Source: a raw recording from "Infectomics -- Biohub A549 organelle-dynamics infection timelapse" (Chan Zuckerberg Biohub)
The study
Live A549 human lung adenocarcinoma cells carrying fluorescent organelle reporters are filmed in 3D on Mantis, a label-free and light-sheet microscope, to follow organelles during flavivirus infection. With this marker, the record lists six uninfected fields (well C1) and six fields with Zika virus at MOI 5 (well C2).

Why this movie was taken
It is one uninfected control field (no virus or vehicle), for comparison with infected wells. Top: fluorescence; green = G3BP1, a cytosolic protein that gathers in stress granules; magenta = mCherry infection sensor. From general knowledge, such sensors are anchored in the endoplasmic reticulum and move into the nucleus once cut by viral protease. Bottom: label-free phase of the same field, one plane. 66 frames, 10 min apart, from 3 h to 13.83 h after the other wells were infected (taking the archive's time as the first frame); 0.187 µm per pixel. Fluorescence is a projection that may not span the cells' whole depth, with fixed contrast and gamma 0.7; the brightest parts can saturate. Bleaching, drift and focus are uncorrected. Fields of one well can overlap.

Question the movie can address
Without virus, how do the cells, the G3BP1 signal and the sensor signal behave over about 11 h, if they change at all?

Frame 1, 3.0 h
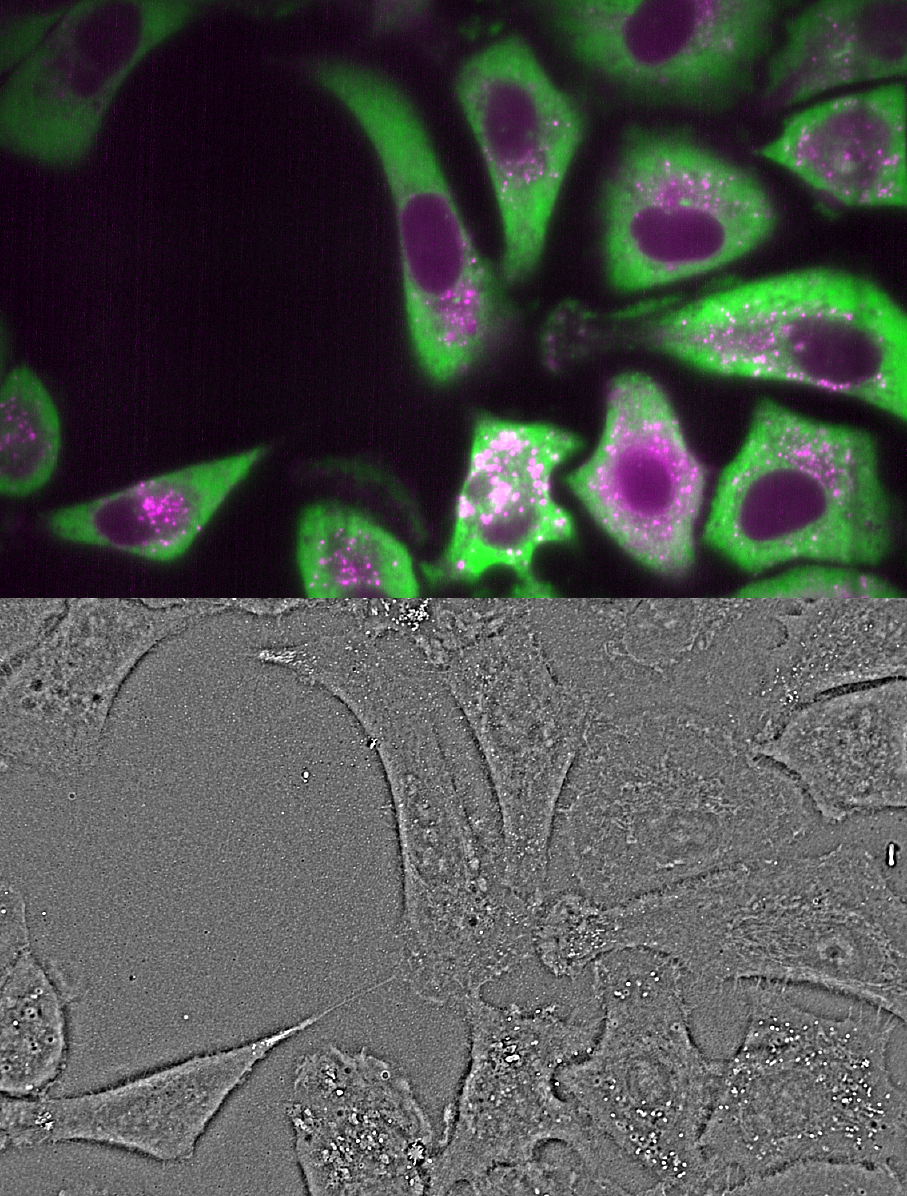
These A549 cells are uninfected and appear unstressed. Their G3BP1 is spread through the cytosol and kept out of the nucleus, with no clear field of stress granules. G3BP1 is an RNA-binding protein. In other work, when translation initiation stalls, it condenses with untranslated mRNA into granules within minutes to an hour, and flaviviruses often interfere with this. The sensor asks a second question: its mCherry should stay at the ER until viral protease frees it to enter the nucleus. This well shows how both reporters behave without virus.

The sensor's baseline is not simple. Most cells carry it in puncta clustered beside the nucleus, probably lysosomes or related compartments where mCherry resists degradation, rather than as a clear ER network. Nuclei also hold a faint signal, and one cell has a distinctly brighter nucleus and surrounding cytoplasm. With no protease present, this suggests high expression or leaky release, so nuclear signal alone would not prove infection. Its neighbour is packed with large, partly merged sensor bodies around a dark vacuole-like space, perhaps overloaded or unhealthy.

The cells are subconfluent and spread, several drawn out with thin tails bordering open substrate, as in motile cells. Phase-bright granules in some are probably lipid droplets or lysosome-related bodies.

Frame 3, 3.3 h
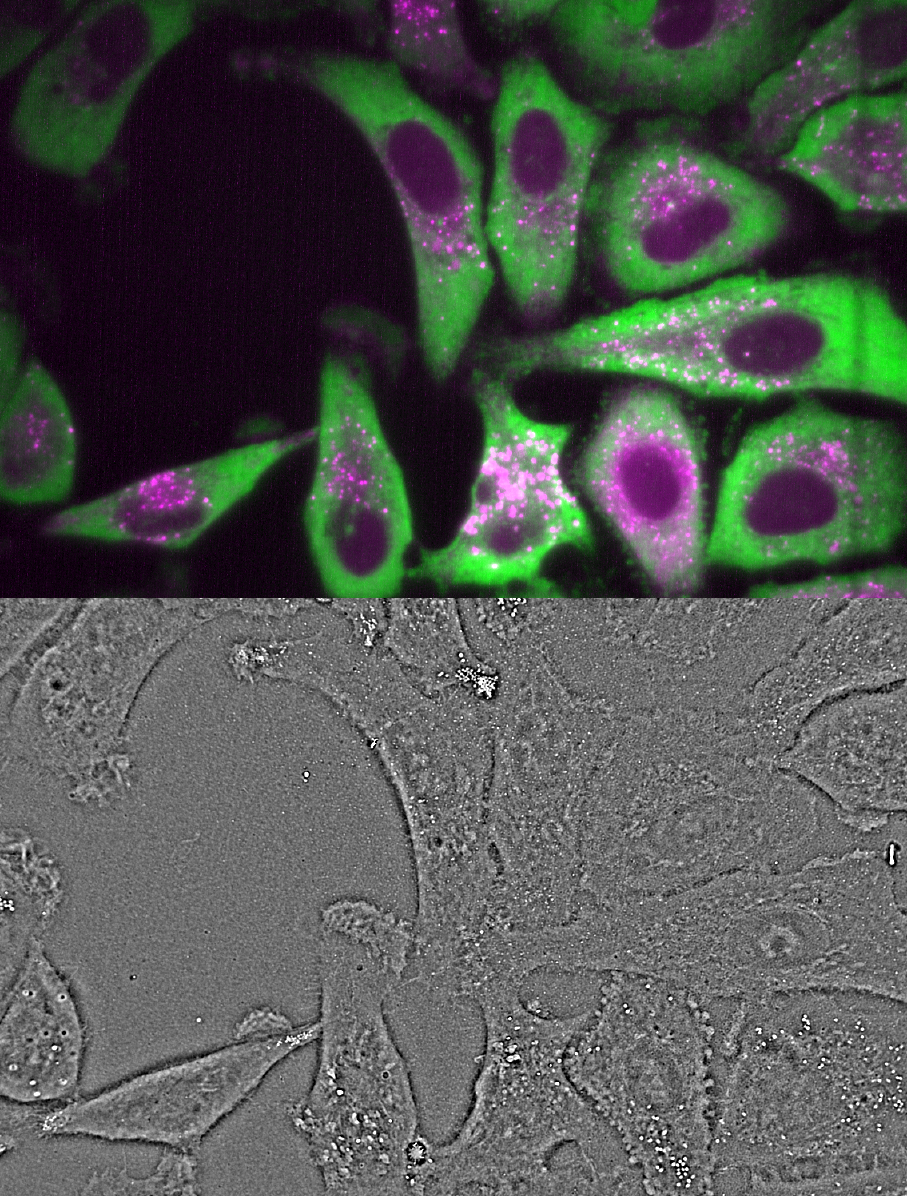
These uninfected cells are migrating fast, and neither reporter shows an infection-like or stress-like change. The cell at the lower edge pushes a broad, ruffled lamella into the gap and brings its nucleus into view at the rear. The long cell beside the gap shifts its nucleus most of a nuclear length toward its own ruffled tip. Specks on the substrate stay put, so this is cell movement, not stage drift. Rac-driven, branched actin assembly probably powers such ruffles, while myosin pulls up the rear.

Sensor puncta lie ahead of the nucleus in the first cell but behind it in the second, consistent with microtubule-tethered vesicles rather than a fixed front marker.

The vacuolated cell extends a new process and keeps its vacuole, which weakens my suggestion that it is unhealthy. Its brighter-nucleus neighbour draws in a corner and gains a beaded margin, perhaps small blebs or retraction fibres. G3BP1 remains diffuse; an isolated juxtanuclear spot in one cell is too little to call a stress granule.

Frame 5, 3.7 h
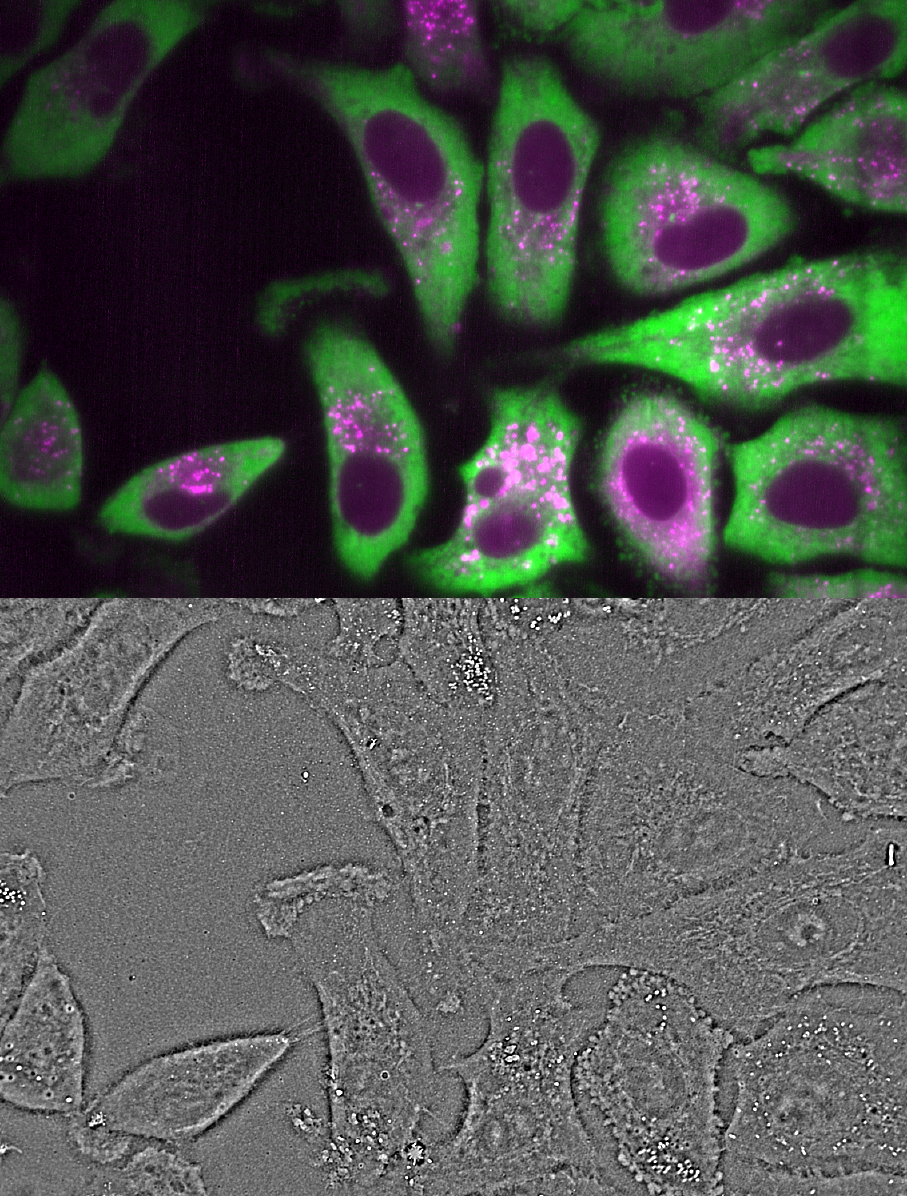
These cells are cycling between protrusion and retraction rather than simply advancing. The lower gap cell loses its first ruffle by 3.5 h, then by 3.7 h throws a broader one farther into the open substrate. Its front shows as a G3BP1-bright arc beyond a dim, thin lamella. That is probably thicker, folded cytoplasm filled with soluble G3BP1, not recruitment of the protein to the edge.

A slender spindle cell at the lower left of the gap reaches this neighbour and keeps contact until 3.5 h, then lets go and shortens from both ends, leaving fine strands, probably retraction fibres, as myosin pulls against yielding adhesions.

The brighter-nucleus cell now has beads around most of its margin, with G3BP1 in them, so they hold cytoplasm. In the overloaded neighbour, the body I called a vacuole excludes G3BP1 and holds faint sensor signal, as nuclei do; a micronucleus is possible.

G3BP1 elsewhere stays diffuse despite these shape changes, and no additional nucleus clearly gains sensor.

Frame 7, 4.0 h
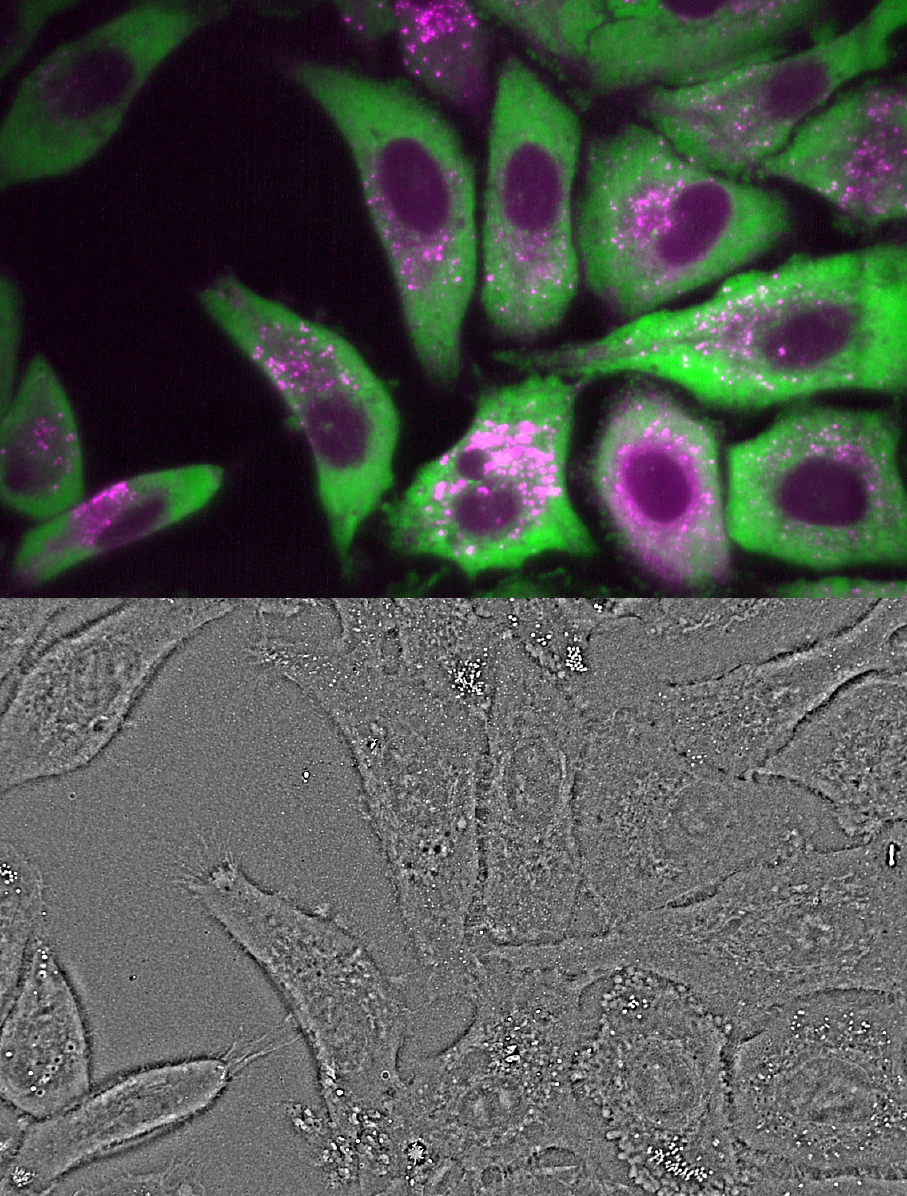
Several cells bordering the gap are withdrawing their ruffles while their bodies keep moving. The lower gap cell folds its broad lamella into a small knob by 3.8 h. By 4.0 h it is a narrow spindle pointing from that same side into the gap, its nucleus about 12 µm farther forward and its rear drawn into a tail. The G3BP1 arc vanishes with the ruffle, which supports trapped cytoplasm rather than recruitment. Fine spikes ahead of the tip could be filopodia or retraction fibres from a brief advance between frames.

The lower-left spindle cell has re-extended away from this neighbour, its nucleus following by about as much while several strands trail from its withdrawing end. Contact inhibition of locomotion could explain this separation.

The overloaded cell spreads toward the vacated substrate and keeps its rounded body. Near the upper right, one cell's nucleus turns, its sensor vesicles still gathered at the concave side, probably around the centrosome.

G3BP1 remains diffuse, and no additional nucleus clearly gains sensor.

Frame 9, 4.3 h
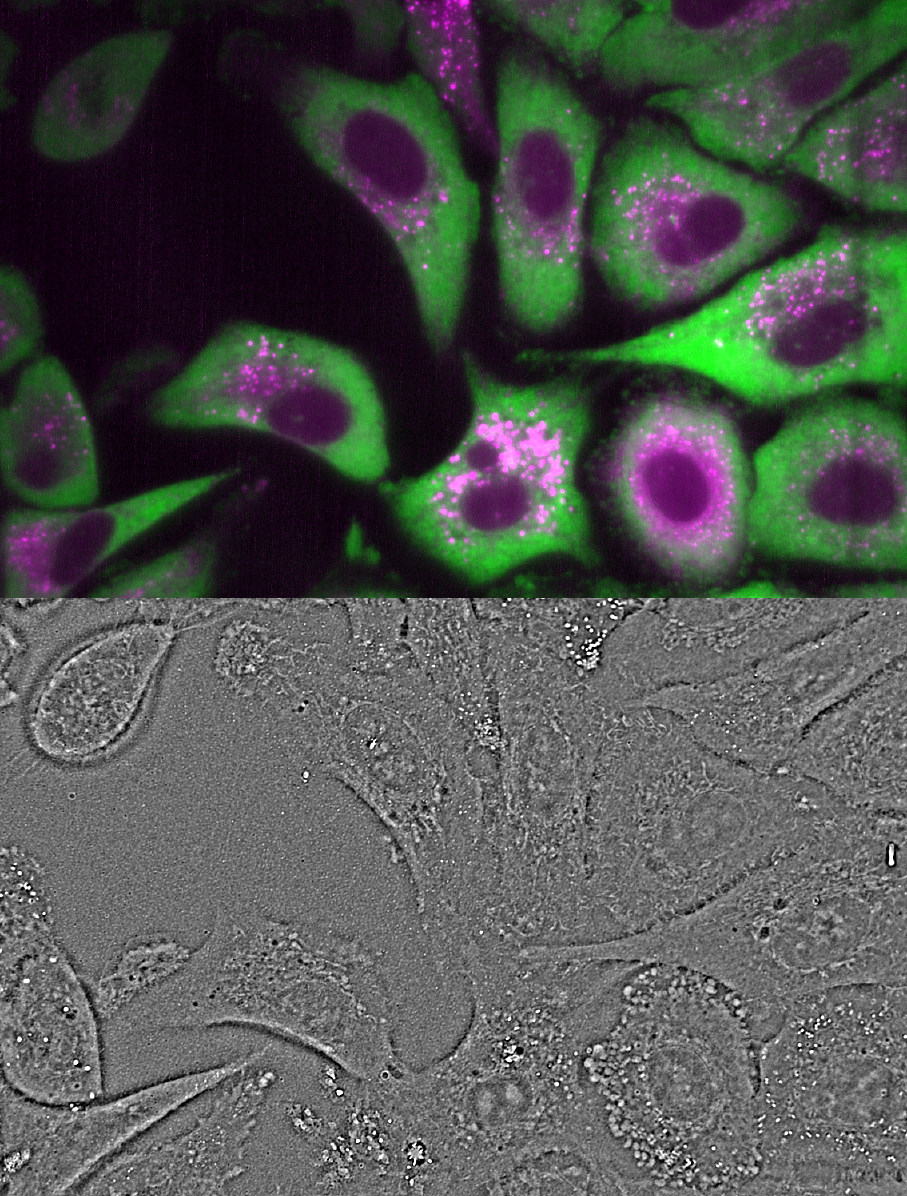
The cells bordering the gap are repolarizing, while a spread cell at the upper left enters mitosis. That cell still has an intact, G3BP1-free nucleus at 4.2 h. By 4.3 h it has drawn in to a compact teardrop trailing radial fibres, and a G3BP1-poor bar, probably chromosomes on a spindle, lies between two sensor clusters. Its dimmer G3BP1 fits a rounder cell sitting partly outside the imaged depth.

The lower gap cell gives up its narrow tip by 4.2 h and throws out a ruffle, edged by G3BP1-containing cytoplasm, from its flank. By 4.3 h its body and nucleus have swung round toward that side, which suggests local actin assembly set the new axis before the nucleus followed. The lower-left spindle cell keeps withdrawing from the gap: its nucleus and sensor vesicles move about 9 µm farther away while a tapered tail still points back toward it.

The cell with the concave nucleus bends it further, into two lobes around the sensor vesicles, perhaps through cytoskeletal pulling at the centrosome. The beaded cell rounds slightly and its beads coarsen. G3BP1 stays diffuse, and no new nucleus clearly gains sensor.

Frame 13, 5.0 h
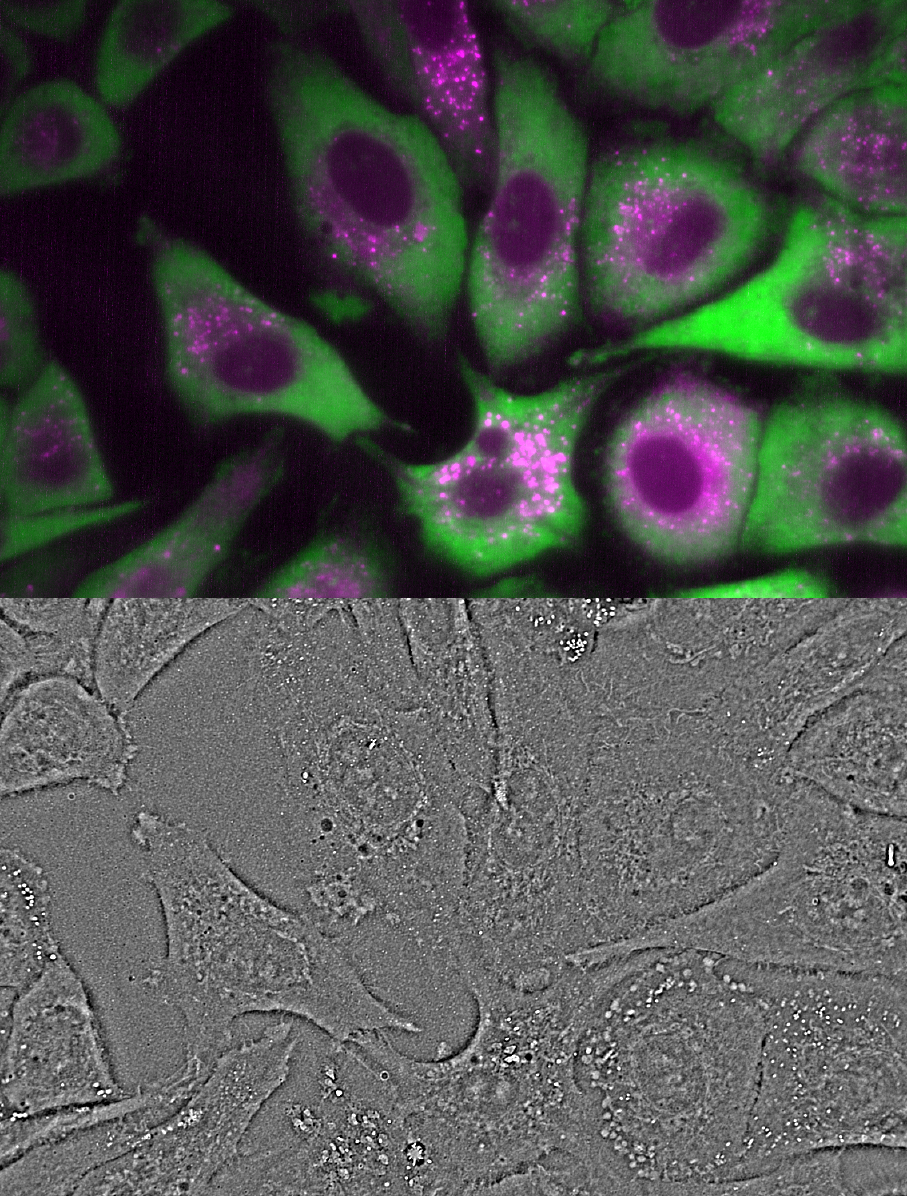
The gap is being reoccupied as individual cells lose or change their fronts, and the upper-left mitosis completes. By 4.5 h two cells with G3BP1-free nuclei lie where the teardrop was, each with sensor puncta beside its nucleus, so chromosome alignment, cleavage and nuclear rebuilding took about 20 minutes.

The lower gap cell carries its nucleus about 14 µm toward its new front behind a ruffle that fans out until 4.7 h and is gone by 4.8 h. A concave edge between two corners remains, suggesting tension between adhesions, while its rear thins to a tail. The lower-left spindle cell withdraws until only a narrow strand remains in view, and a neighbour extends into the vacated space. The long cell above the gap starts a fresh ruffle.

The beaded cell loses many beads and broadens against its neighbour, favouring reversible blebbing over progressive death. The two-lobed nucleus relaxes to a bean, so its folding is also reversible. G3BP1 stays diffuse, and no further nucleus clearly gains sensor.

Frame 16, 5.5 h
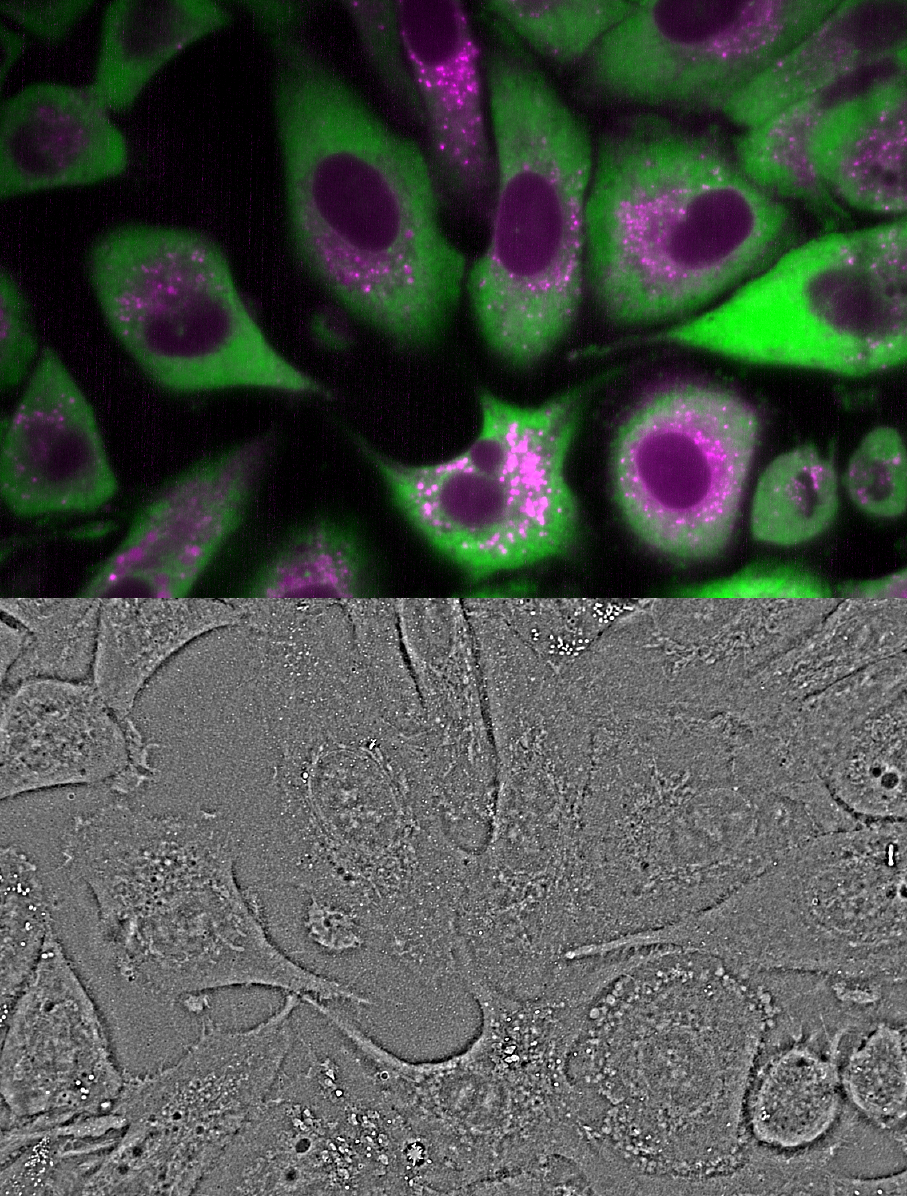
A spread uninfected cell beside the beaded cell divides, so the control population is proliferating as well as migrating. It still has an intact, G3BP1-free nucleus at 5.2 h. By 5.3 h it has drawn in and lost that smooth boundary, leaving only an irregular G3BP1-poor patch, probably condensed chromosomes that exclude it after nuclear envelope breakdown. Sensor puncta flank this patch on two sides, perhaps gathered at the spindle poles, and by 5.5 h each of two small rounded daughters has a share. Envelope breakdown and cleavage thus fit within about 20 minutes, quick for a cancer cell and matching the earlier upper-left division. At this pace, 10-minute sampling can miss the furrow. G3BP1 forms no evident granules throughout.

The beaded cell, its neighbour withdrawn, now carries beads along that freed border too. The lower gap cell moves its nucleus about 15 µm farther from the overloaded cell behind a broad front, trailing a thin tail.

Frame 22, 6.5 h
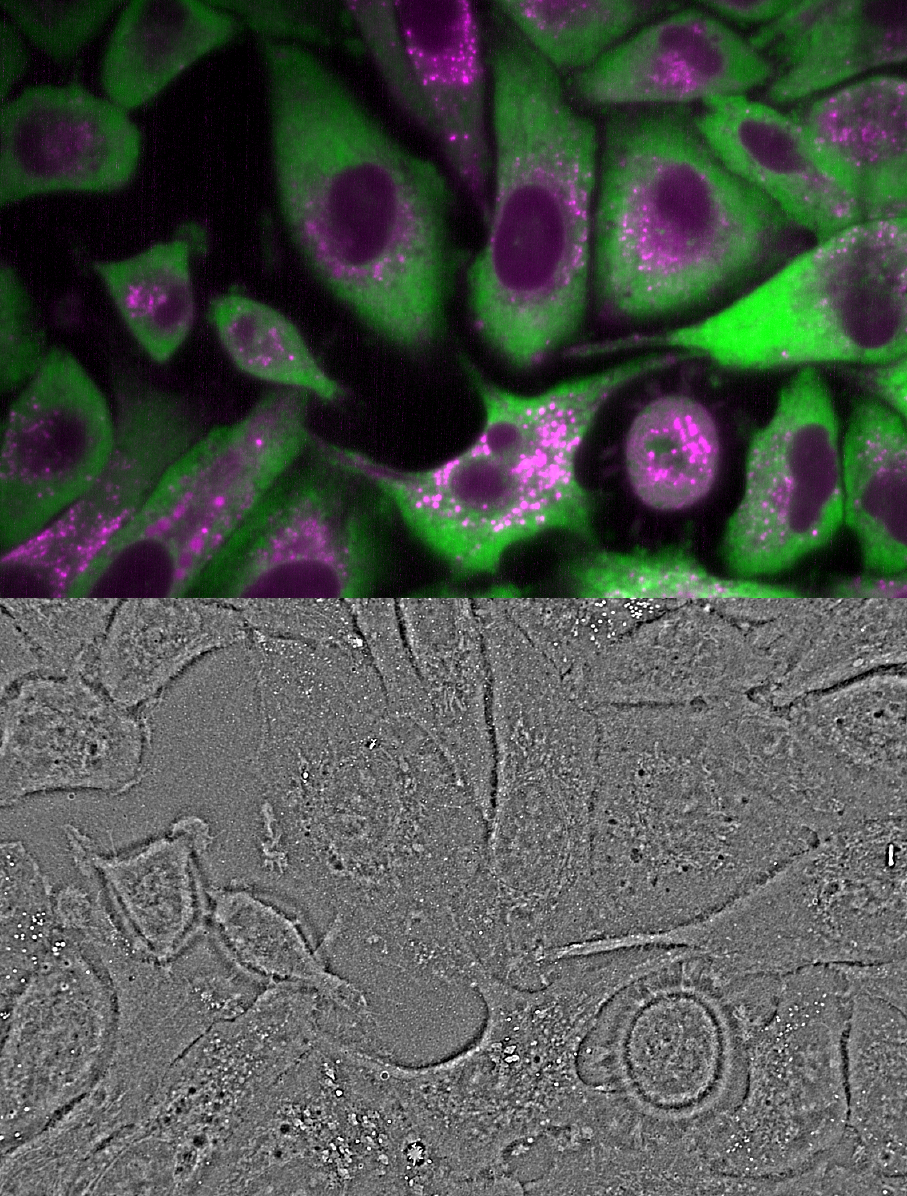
Mitosis now dominates this uninfected field. The lower gap cell, migratory and with an intact nucleus at 6.0 h, rounds by 6.2 h with its sensor puncta in two clusters. It is two joined daughters at 6.3 h, each with sensor puncta, and by 6.5 h both are respreading; one stretches toward the parent's former tail, perhaps along adhesions or retraction fibres left behind.

The beaded cell follows. It contracts to a half-moon around a smaller nucleus at 6.3 h, then by 6.5 h rounds up, ringed by radial fibres. Its smooth nucleus gives way to a dark, irregular ring, probably prometaphase chromosomes excluding G3BP1 around the spindle. Mitotic entry further weakens my earlier worry that its beads meant death.

The 5.5 h daughters flattened by 5.7 h and rebuilt G3BP1-free, lobed nuclei. A cell at the upper edge also probably divides: large and flat at 6.2 h, it is a rounded cell with clustered sensor at 6.3 h, and by 6.5 h a smaller, respread cell with a lobed nucleus lies there. G3BP1 forms no clear granules through these divisions. Mitotic envelope breakdown can mix nuclear and cytoplasmic sensor without protease.

